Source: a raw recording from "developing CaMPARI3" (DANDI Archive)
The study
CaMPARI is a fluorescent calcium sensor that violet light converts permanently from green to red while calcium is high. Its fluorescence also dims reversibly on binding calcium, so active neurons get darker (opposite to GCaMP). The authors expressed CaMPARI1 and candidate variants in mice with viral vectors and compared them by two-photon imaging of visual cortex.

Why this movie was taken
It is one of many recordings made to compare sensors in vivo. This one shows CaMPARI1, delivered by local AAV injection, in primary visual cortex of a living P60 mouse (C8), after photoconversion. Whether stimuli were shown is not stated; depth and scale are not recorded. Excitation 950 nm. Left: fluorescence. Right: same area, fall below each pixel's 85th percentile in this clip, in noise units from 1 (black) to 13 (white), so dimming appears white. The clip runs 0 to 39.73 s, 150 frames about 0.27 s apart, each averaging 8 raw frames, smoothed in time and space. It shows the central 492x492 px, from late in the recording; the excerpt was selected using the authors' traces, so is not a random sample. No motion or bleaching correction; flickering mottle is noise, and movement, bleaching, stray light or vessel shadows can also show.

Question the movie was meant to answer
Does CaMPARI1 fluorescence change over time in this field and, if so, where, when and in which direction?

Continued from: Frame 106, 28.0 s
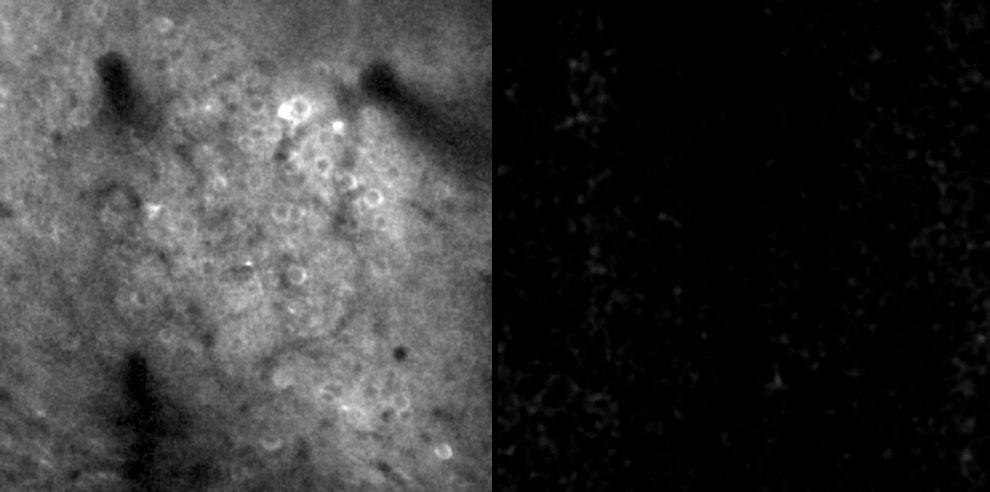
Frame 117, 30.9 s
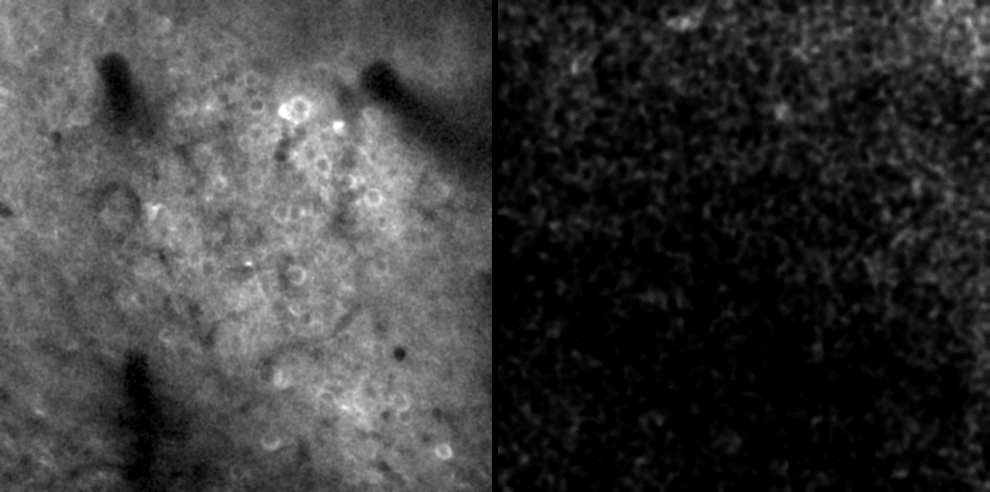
The labelled neurons first stay quiet, then the tissue dims broadly, and the bright filled neuron may be starting another calcium rise. Until 29.3 s CaMPARI1 sits near reference almost everywhere and the pale structure's weak spot is lost, as expected of low calcium in a stable, bright field.

Dimming begins faintly at 29.9 s and builds by 30.9 s across the neuropil on both sides of the large vessel and around the short vessel, strongest beyond the large one. It crosses vessels and outlines few cells, while the tissue around the pale structure changes less. Neuropil calcium could contribute, but a change in blood absorption is likelier; ring-shaped cells do not alter shape together, so a change of focus has little support.

Against this background a small spot emerges over the filled neuron by 30.9 s, dimmer than its surroundings by a little under half of its strongest rise. Its earlier rises began this faintly, but one frame cannot establish a fourth; sustained dimming would support it.

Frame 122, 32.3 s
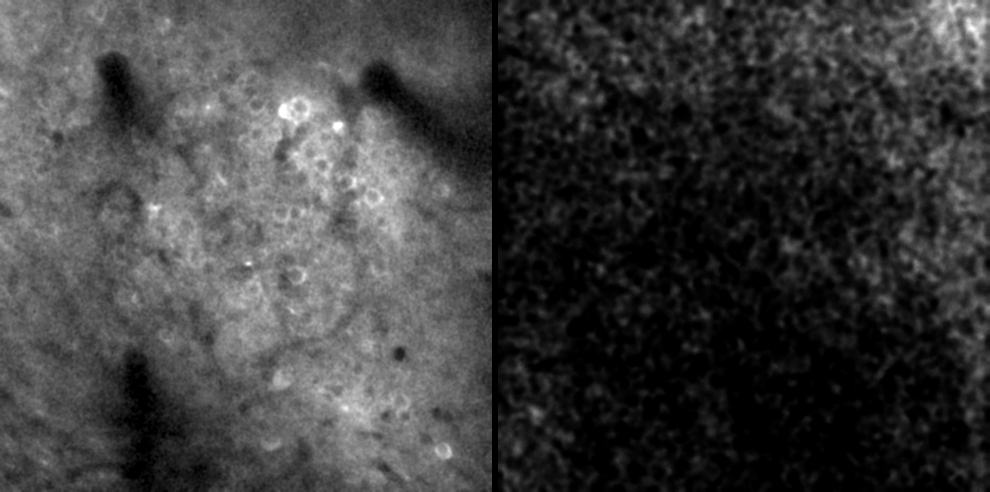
The bright filled neuron does not develop a fourth calcium rise of the earlier size. The dim spot in its CaMPARI1 is about as strong at 31.2 s, weakens from 31.5 s and largely sinks into the surrounding dimming by 32.0–32.3 s. A few spikes could do this, and the signal is less than half as large as the three longer episodes.

The neuropil dims further beyond the large vessel and in a broad band on its near side, building over roughly a second, while the tissue around the pale structure stays mostly near reference. This gradient again crosses the labelled cluster without picking out somata, as blood absorbing light above would; neuropil calcium could add to it. A small spot beyond the third vessel, strongest around 31.7–32.0 s, returns where one appeared before. It may be a weakly labelled process with brief calcium, but it lies on no clear soma and is weak evidence.

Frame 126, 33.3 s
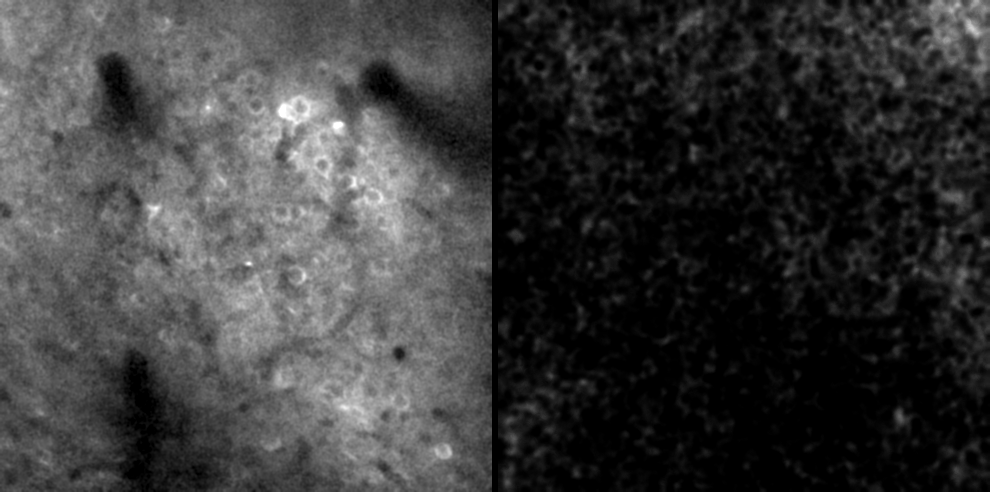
One small neuron among the rings near the far-edge cell probably has a brief calcium rise. A compact spot of CaMPARI1 dimming appears over this cell, one of a pair of rings, by 32.8 s and reaches about 5% below its surroundings at 33.1–33.3 s while the neuropil brightens, so it is not simply part of the broad dimming. Its ring becomes less distinct as it dims, as expected when a faint rim of cytoplasm darkens toward the neuropil. A sideways shift would change it by well under 1%, and the far-edge cell nearby keeps its shape within noise, though a slight change of depth is not excluded.

The widespread dimming is about as strong at 32.5 s, then eases across both the near-side neuropil and the rest of the cluster, remaining clearest beyond the large vessel. So broad a recovery again suits reversing blood absorption, with falling neuropil calcium possible.

A faint spot over the bright filled neuron outlasts part of the background dimming but does not strengthen, so at most a small calcium rise is supported there.

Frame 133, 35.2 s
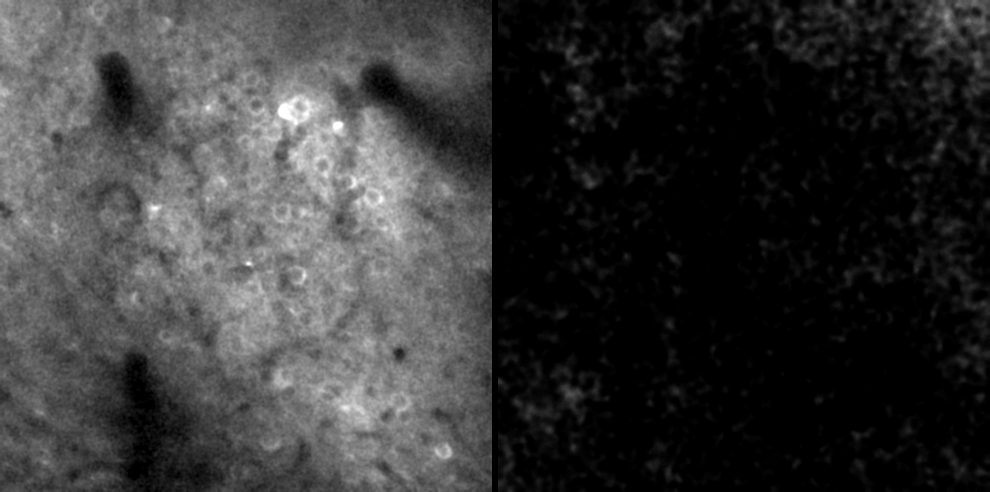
The labelled neurons return to low calcium or stay there, with no new soma-wide rise. In the bright filled neuron, CaMPARI1 is indistinguishable from reference by 35.2 s, and the faint spot noted over it is lost, so no fourth calcium rise of the earlier size developed.

The small neuron near the far-edge cell recovers gradually: its spot weakens from 33.6 s, is at about half strength by 34.1 s and leaves only a trace by 35.2 s. A smooth decline over one to two seconds resembles the other cells' recoveries and fits brief spiking followed by calcium clearance and release from the sensor. It is a single small event, so the reading stays tentative.

The neuropil on the large vessel's near side brightens gradually over the interval, leaving weak dimming mainly beyond that vessel. Patchy traces linger near the short vessel and in sparsely labelled tissue beside the third vessel, without outlining somata. This slow recovery suits reversing blood absorption, with falling neuropil calcium a possible addition.

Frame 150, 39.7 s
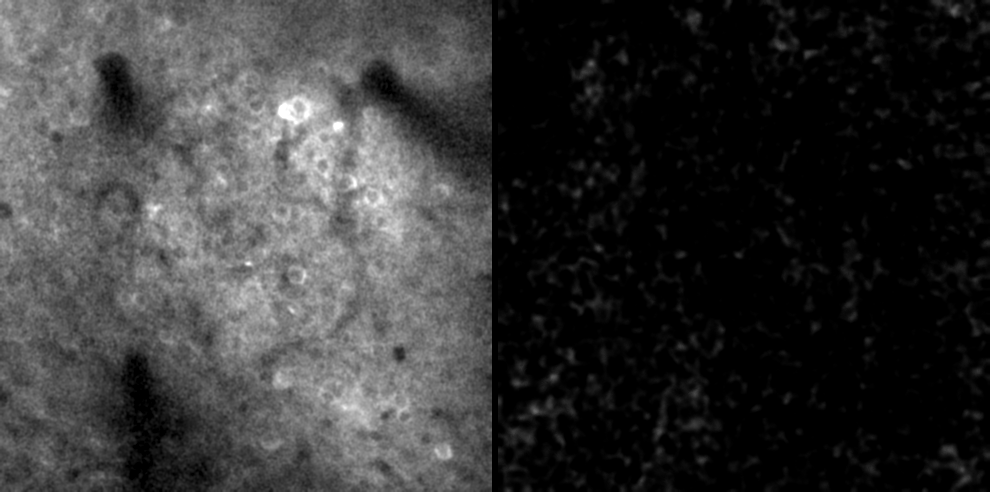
The labelled neurons end the clip at low calcium, with no new soma-wide rise. CaMPARI1 in the bright filled neuron, its fainter partner, the faint ring-shaped neuron toward the large vessel and the pale structure stays near reference, so any firing was probably sparse or too brief to detect.

The neuropil dims weakly once more at 36.0 s, on both sides of the large vessel and around the third vessel, while the core of the labelled cluster is spared. It recovers almost completely by 37.3 s, then shows only faint patches that outline no cells. A change in blood absorption explains this better than shared firing, although neuropil calcium could contribute. Fine flecks at 39.7 s accompany a grainier image and are probably noise.

Across the clip, the filled neuron's three dimming episodes remain the best evidence for calcium, together with single rises in its fainter partner and in the faint ring-shaped neuron. Recovery is only partial between the second and third episodes but complete after the third, and the cell ends at its brightest, which argues against bleaching as their cause.

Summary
Cortical neurons here carry CaMPARI1, which dims reversibly when firing lets calcium in and brightens as pumps, exchangers and buffers lower it and the sensor slowly releases calcium. Most labelled neurons stay near their bright reference level, consistent with low calcium. One bright filled neuron beside a prominent ring-shaped cell probably has three calcium rises: at about 0–4 s; at 5.6–13 s, half recovered by about 10 s; and at 18.4–24 s, with a smaller dip near 14.4 s. In the first, a fainter neighbour dims about 13% at 1.1 s, and a deeper punctum, a structure beyond the neighbour and a ring-shaped cell by the large vessel dim with it. A faint ring-shaped neuron toward the large vessel dims from 18.7 s to a peak of about 11% near 21 s and is more than half recovered by 22.1 s. A small neuron near the far edge falls about 5% at 33 s. Neuropil dims diffusely around 8–10, 17.6–20, 30–33 and 36 s, crossing vessels without outlining somata, so blood absorption is likelier than shared firing. A possible fourth rise of the filled neuron at 31–34 s stays less than half as large. The field ends near reference at 39.7 s.

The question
Yes: fluorescence changes over time, mainly by transient dimming followed by recovery, the direction expected when calcium rises. The clearest local sites are the filled neuron (dimmest near 1.1, 7.5–8.0 and 19.2–20.3 s; near reference at 4 s and after 24 s), its fainter neighbour (1.1 s) and the faint ring-shaped neuron (21 s). The tissue moves sideways far too little to cause these dips. The filled soma looks hollower in all three rises because its centre dims out of image saturation, so that is not evidence of refocusing. Ring-shaped cells elsewhere do not change shape together. A slight change of depth still cannot be excluded, so the calcium reading is probable, not proven. The pale structure beside the thin vessel dims on and off until about 25 s and remains unresolved. The broad dimming beyond the large vessel is better explained by blood absorption. Recovery argues against bleaching. The map shows only dimming, so small increases above reference could be missed. This selected excerpt cannot show how common such responses are.

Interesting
First, the filled neuron and its fainter neighbour dim together at 0–3 s with at least three other sites, but the neighbour is unchanged in the filled cell's two later rises. They may share input intermittently; spill-over of light from the filled cell is unlikely, since it should recur. Confidence is moderate; longer motion-corrected recordings with paired electrical recording would test it.

Second, the diffuse dimming recurs at irregular intervals of about 4–13 s, strongest beyond the large vessel. Vasomotion at 0.05–0.25 Hz is known in awake mouse brain [PMC12361817], and surface-vessel changes dim even calcium-insensitive GFP under two-photon imaging [PMC12119086]; the vessels in this plane do not measurably widen. Confidence is low to moderate; a vascular dye, a calcium-insensitive fluorophore and heartbeat and breathing records would separate the causes.

Third, the filled neuron's second rise takes several seconds to fade, longer than its first. Prolonged firing, slow calcium release from CaMPARI1 (0.29 per second when purified [PMC6202339]) or extra calcium buffering by high expression could each do this. Confidence is low; electrical recording, a faster sensor and a lower viral dose would test it.

